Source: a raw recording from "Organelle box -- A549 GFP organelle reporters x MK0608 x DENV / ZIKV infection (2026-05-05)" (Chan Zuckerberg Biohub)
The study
Live human lung adenocarcinoma cells (A549), each well carrying one GFP organelle marker and one mCherry virus reporter, are imaged with the antiviral MK-0608 (blocks viral genome replication) or its solvent DMSO, with or without dengue (DENV) or Zika virus.

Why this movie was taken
It is one of 16 fields of well D2, uninfected with DMSO, a control for the infected and drug-treated wells. It was not chosen for what it shows; fields of one well may overlap. Top left: GFP-G3BP1, a stress granule marker (maximum projection, perhaps not the cells' whole depth). Top right: label-free phase, one plane. Bottom left: mCherry pAL40, a DENV infection sensor; from general knowledge, such sensors are anchored in the endoplasmic reticulum and move into the nucleus when cut by viral protease. Bottom right: merge, GFP green, mCherry magenta. Spinning-disk confocal, 0.353 µm per pixel, fluorescence reduced in size, gamma 0.7, fixed contrast; the brightest parts can saturate. Only 4 frames, at 0, 6, 12 and 18 h after the first; cells can move, divide or detach unseen between them. Bleaching, drift and focus are uncorrected.

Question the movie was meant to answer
Without virus or antiviral, how are G3BP1 and the sensor distributed in the cells, and do they, or the cells' number and shape, change over 18 h?

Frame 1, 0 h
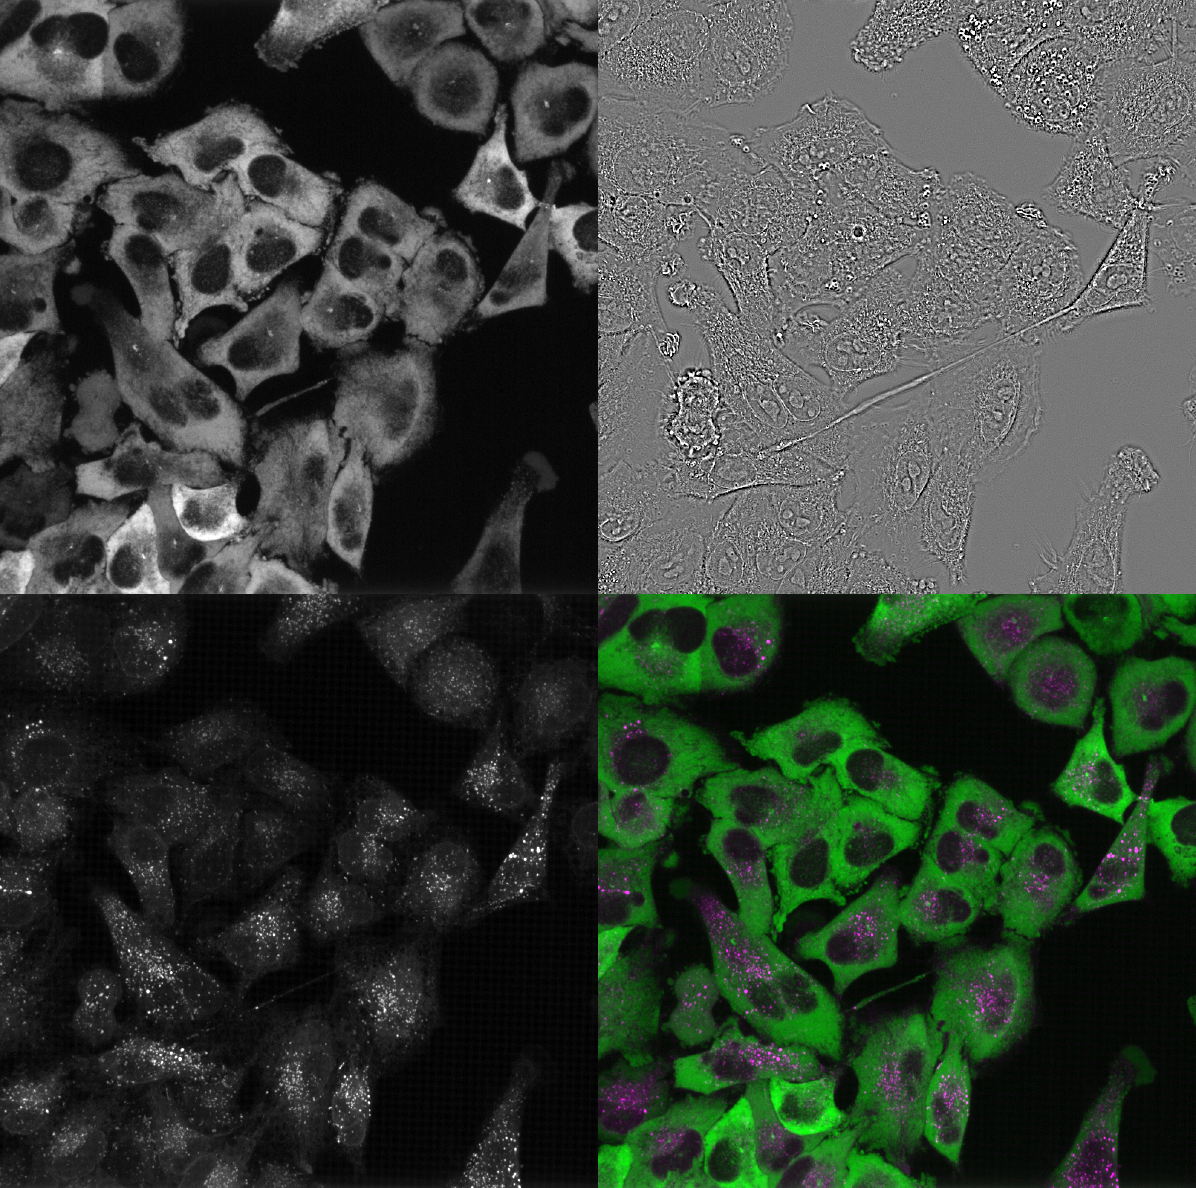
These A549 cells are lung carcinoma epithelial cells, growing as cohesive islands with migratory cells at their margins. G3BP1 is an RNA-binding protein that normally stays dispersed in the cytoplasm. When stress stalls translation, it binds the released mRNA and condenses into stress granules. The sensor should stay outside the nucleus unless viral protease cuts it. With neither virus nor drug, this well tests whether the reporters and the cells stay stable by themselves.

The cells look largely unstressed. G3BP1 fills the cytoplasm smoothly and is depleted from nuclei, at levels that differ from cell to cell. Many cells carry only one or two tiny G3BP1 dots, often beside the nucleus; these are too few for a typical stress granule response and might mark centrosomes, though no marker here tests that. The sensor shows no clear nuclear filling. It forms faint haze, a nuclear rim in some cells, and many puncta clustered around or over nuclei, possibly lysosomes holding acid-resistant mCherry.

Most cells are flat, with visible nucleoli. One elongated cell appears binucleate, and a spindle-shaped cell trails a very long, thin process. A refractile, two-lobed cell at the left lacks a G3BP1-poor nucleus, so it is probably finishing division, although a rounding, dying cell remains possible.

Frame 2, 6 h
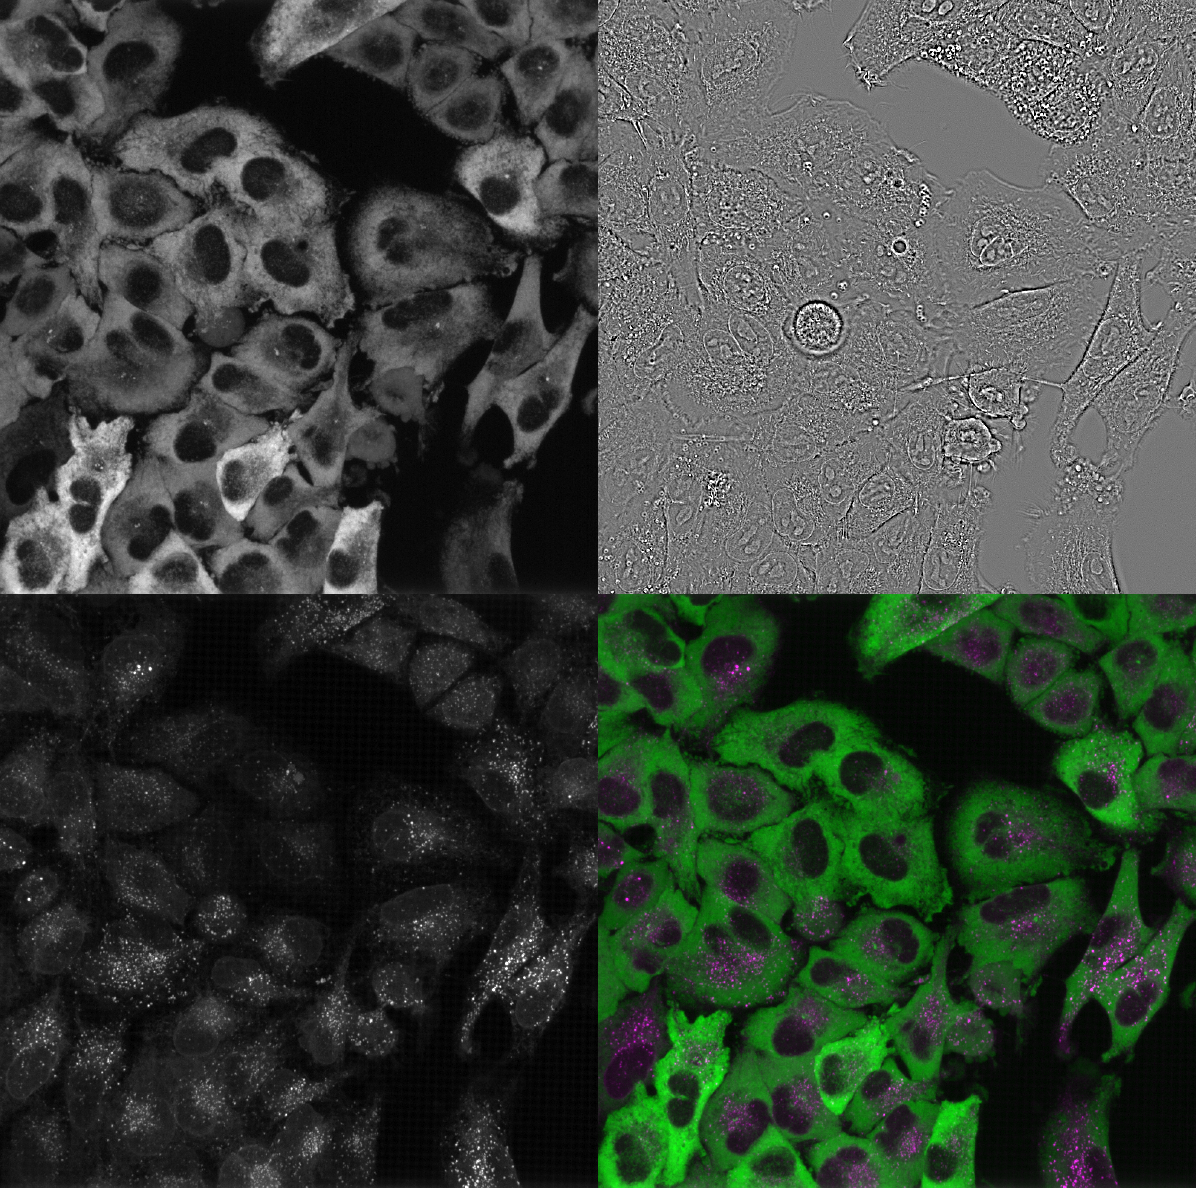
The culture keeps growing and rearranging without a stress response. Cells have spread and moved into most of the gaps within the central island, so neighbours now meet where there was bare substrate; bare area falls from about 19% to 10% of the field. Division adds to this. Near the upper right, two small cells with a straight shared border sit where one large cell was, and a neighbour has probably divided too. One cell in the island has rounded up, and G3BP1 fills it without a nuclear gap, as expected once the nuclear envelope breaks down in mitosis. Two smaller, blebbing cells at the island's right margin already hold small, faint G3BP1-poor nuclei, so they are probably daughters just leaving mitosis. The two-lobed cell is gone and flat cells occupy its place, which fits completed division but cannot prove it.

G3BP1 stays smooth in the cytoplasm, with only the same sparse dots. The sensor keeps its perinuclear puncta and faint rims, without bright nuclear filling. A cell at the island's upper edge now also holds a larger, sensor-positive round body that is refractile and only partly G3BP1-poor, perhaps an enlarged lysosome. Two sensor-rich spindle cells now lie where there was one; division or migration could explain the second.

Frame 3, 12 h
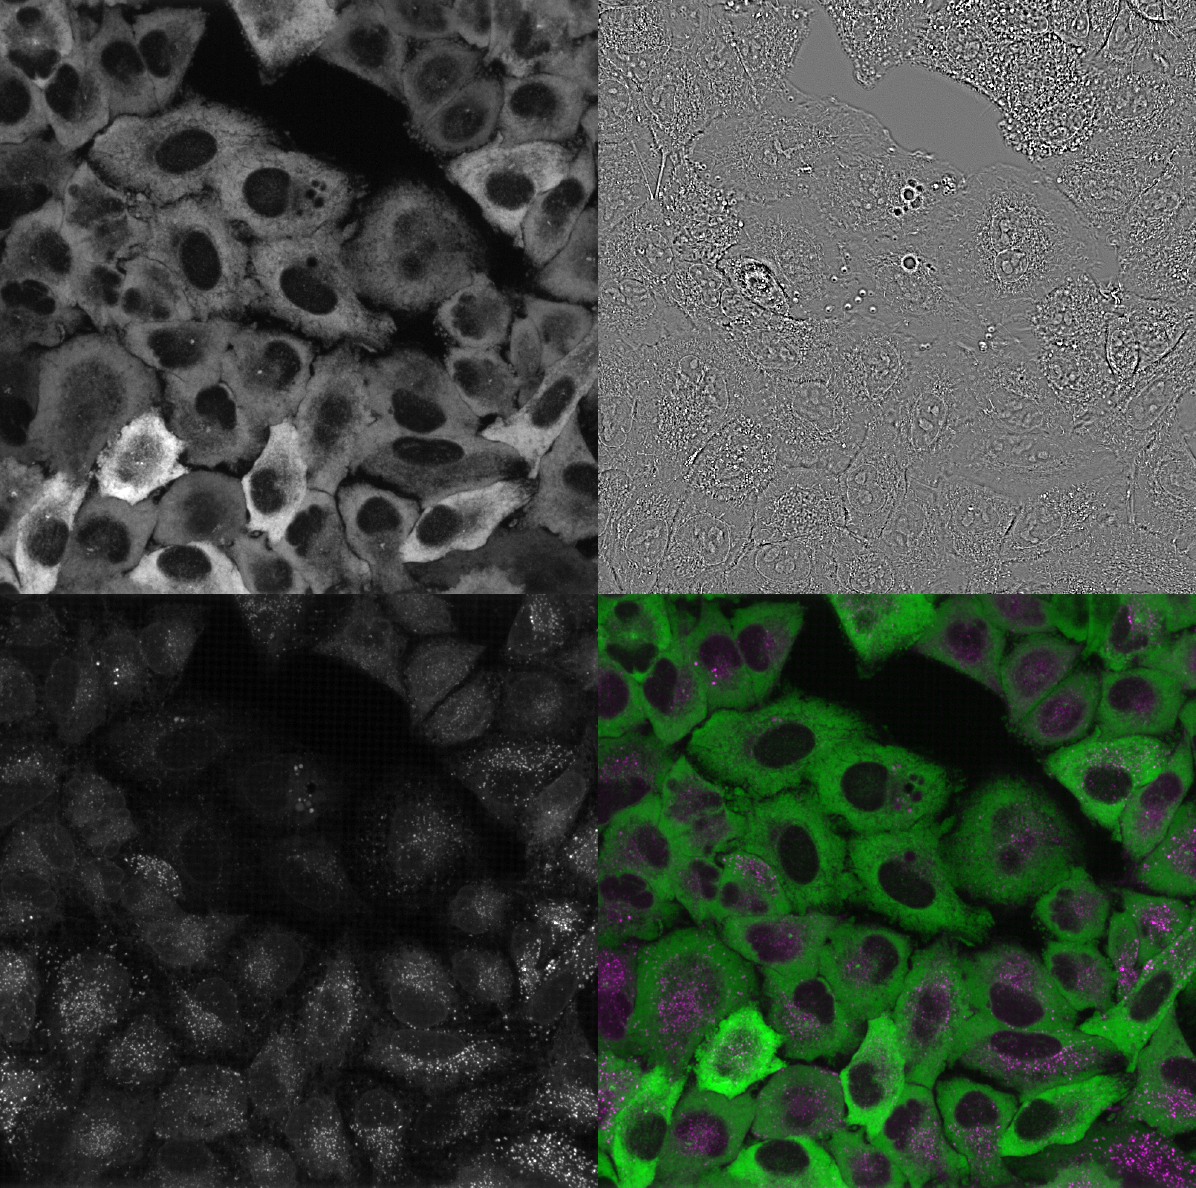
The culture is closing its remaining gaps: cells have spread across the bare substrate right of the island, leaving mainly an open strip along its upper margin, and only about 3% of the field is still bare. Migration, spreading and division all contribute. At the upper left, a cell with one nucleus and unusually bright sensor puncta at 6 h has been replaced by two nuclei with a seam between them, most likely daughters, with the brightest puncta still beside one nucleus. The rounded island cell is no longer round, as expected after mitosis, though its daughters cannot be identified. Flat cells occupy the place of the two marginal cells, which favours re-spreading.

G3BP1 still fills the cytoplasm without widespread granules. One G3BP1-rich cell is compact and spiky, with a few dots and a shallow nuclear gap, its centre holding about half the signal of its rim; thick cytoplasm over the nucleus could explain this, and one cell is not a culture-wide stress response. The sensor remains perinuclear and punctate, without bright nuclear filling.

The upper-edge cell that held one sensor-positive body now has a cluster of refractile, G3BP1-free bodies beside its nucleus. They are not alike: the largest excludes the sensor too, so a lipid droplet or fluid-filled vacuole is possible, while others carry moderate sensor signal and may be enlarged lysosomes. The brightest sensor spots lie beside the G3BP1-free bodies rather than in them. A small, refractile, sensor-rich cell left of the island's centre could be recently divided or damaged.

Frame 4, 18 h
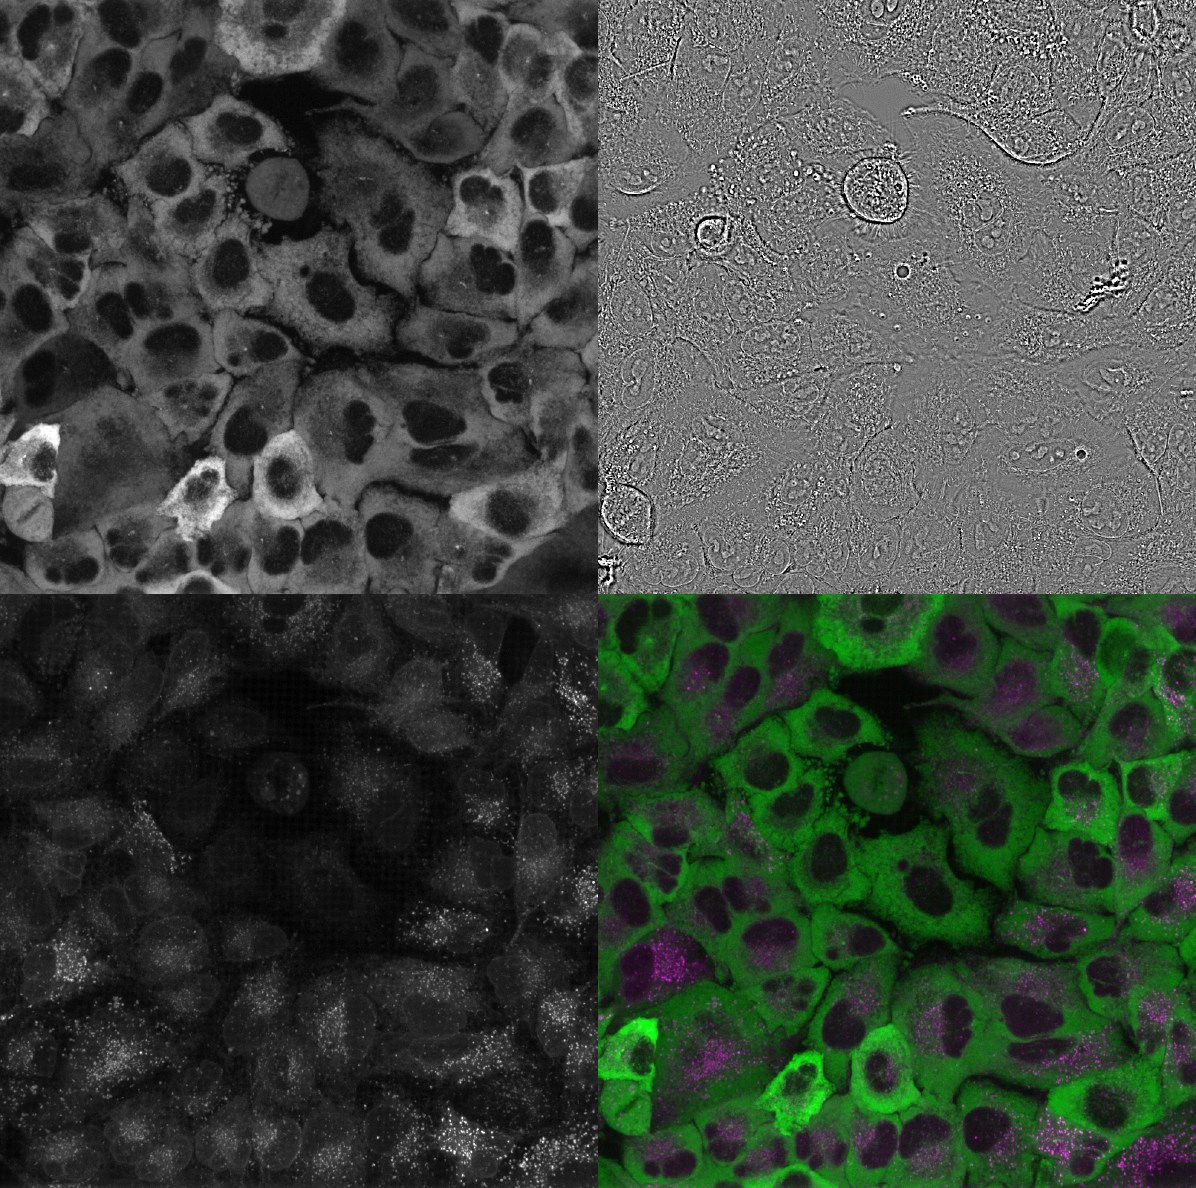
The population is still dividing, and this frame gives the clearest evidence so far. A newly rounded cell at the lower left carries a straight G3BP1-poor bar across cytoplasm that is otherwise evenly filled, as expected of a metaphase plate whose packed chromosomes exclude the protein. A second rounded cell, beside the last gap, is held by thin radial retraction fibres. It has a fainter G3BP1-poor streak inside a sensor-poor central zone, which fits chromosomes in the spindle region that ER membranes leave free in mitosis [PMC9066052]. It lies where the cell with refractile bodies was and still holds a refractile body and coarse sensor spots, so it is probably that cell, able to enter mitosis with them. Smaller cells have replaced a large flat one beside it, probably through division, though migration could contribute. A small, round, refractile body left of the island's centre, about 11 µm across, could be a dying or detaching cell.

The open strip has shrunk to a remnant, with less than 1% of the field bare, as cells spread in from both sides. If the spiky, G3BP1-rich cell is the one seen at 12 h, its lobed nuclear void is now sharp, which argues against lost nuclear exclusion. G3BP1 remains smooth with sparse dots, and the sensor perinuclear and punctate. Over 18 h neither reporter changes its distribution culture-wide, while the cells become more crowded; the brightest sensor puncta are about a quarter dimmer than at 0 h and G3BP1 slightly dimmer.

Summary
A549 cells grow as a cohesive epithelial sheet: marginal cells spread onto bare substrate while others round up and divide. G3BP1 stays soluble in the cytoplasm while translation is undisturbed, and the sensor should stay outside the nucleus without viral protease. At 0 h, cell islands were separated by wide gaps, G3BP1 was smooth and nucleus-depleted, and the sensor formed perinuclear puncta with faint rims. By 6 h, cells had filled much of the central space, one had rounded up without a nuclear void, probably in mitosis, and two small cells with faint nuclei were probably just leaving it. By 12 h, they had covered the substrate to the right, an upper-left cell had probably divided, and one cell held a cluster of refractile, G3BP1-free bodies. By 18 h, only a remnant of the upper gap stayed open. A rounded cell with a G3BP1-poor bar looked like metaphase, and another, held by retraction fibres and with a sensor-poor centre, was probably mitotic too. Bare area fell from about 19% to 10%, 3% and under 1%. Division, migration and spreading together produced the crowding; their shares cannot be separated at 6 h intervals.

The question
The movie answers this clearly for distribution and partly for change. In all four frames, G3BP1 is diffuse and cytoplasmic, with sparse dots but no widespread granules; its signal over nuclei is about a quarter of that in nearby cytoplasm at both 0 and 18 h. The sensor is perinuclear and punctate without bright nuclear filling. Its faint haze is about as strong over nuclei as beside them and does not shift toward nuclei by 18 h, so a low nuclear level cannot be excluded, but no infection-like change appears. Rounded, probably mitotic cells (6 and 18 h) lose the nuclear void, as expected without a nuclear envelope. By eye count, including cells cut by the edge, cells rise from about 43 at 0 h to about 65 at 18 h, and many become smaller and more closely packed. The brightest sensor puncta dim by about a quarter and G3BP1 by nearly a fifth. Both also decline in another field of this well and in an uninfected, drug-treated well, so this is no peculiarity of this field. The sensor haze does not fall, so bleaching alone is a poor explanation for the puncta; dilution by division, spreading or focus could contribute. Brief granules, deaths and individual lineages could be missed between frames, and one field cannot represent the well.

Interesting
1. Several cells show lobed or multipart nuclear voids, more obviously at 12 and 18 h than at 0 h. Similar nuclei appear in another field of this well and in a drug-treated well, so neither this field nor the drug explains them. They could be nuclei re-forming after division, segregation errors, light damage or folding under crowding. The shapes are fairly clear, but their cause and increase are uncertain. A histone marker imaged every few minutes, with an unilluminated control, would test this.

2. Central island cells already carry less sensor than average at 0 h and become dimmer, while the field average holds steady. Their G3BP1 falls too, from well above average to near it. Spreading into thinner cells could lower both, and a low-expressing lineage could add to it, so they might report infection poorly; the decline is fairly clear, the lineage only a guess. Continuous tracking with a volume marker, and infection with independent staining for viral protein, would test these ideas.

3. One cell gains a sensor-positive refractile body at 6 h, holds a mixed cluster of G3BP1-free bodies at 12 h, and probably rounds up for mitosis at 18 h with some still inside. A similar single body lies in or over a neighbouring cell in every frame, probably the same one, with clear sensor signal only at 0 h. Sensor-positive bodies suggest enlarged lysosomes or engulfed debris; the largest in the cluster excludes both reporters and could be lipid or a vacuole, with low confidence. LysoTracker or LAMP1, a lipid dye and z-stacks would distinguish these.

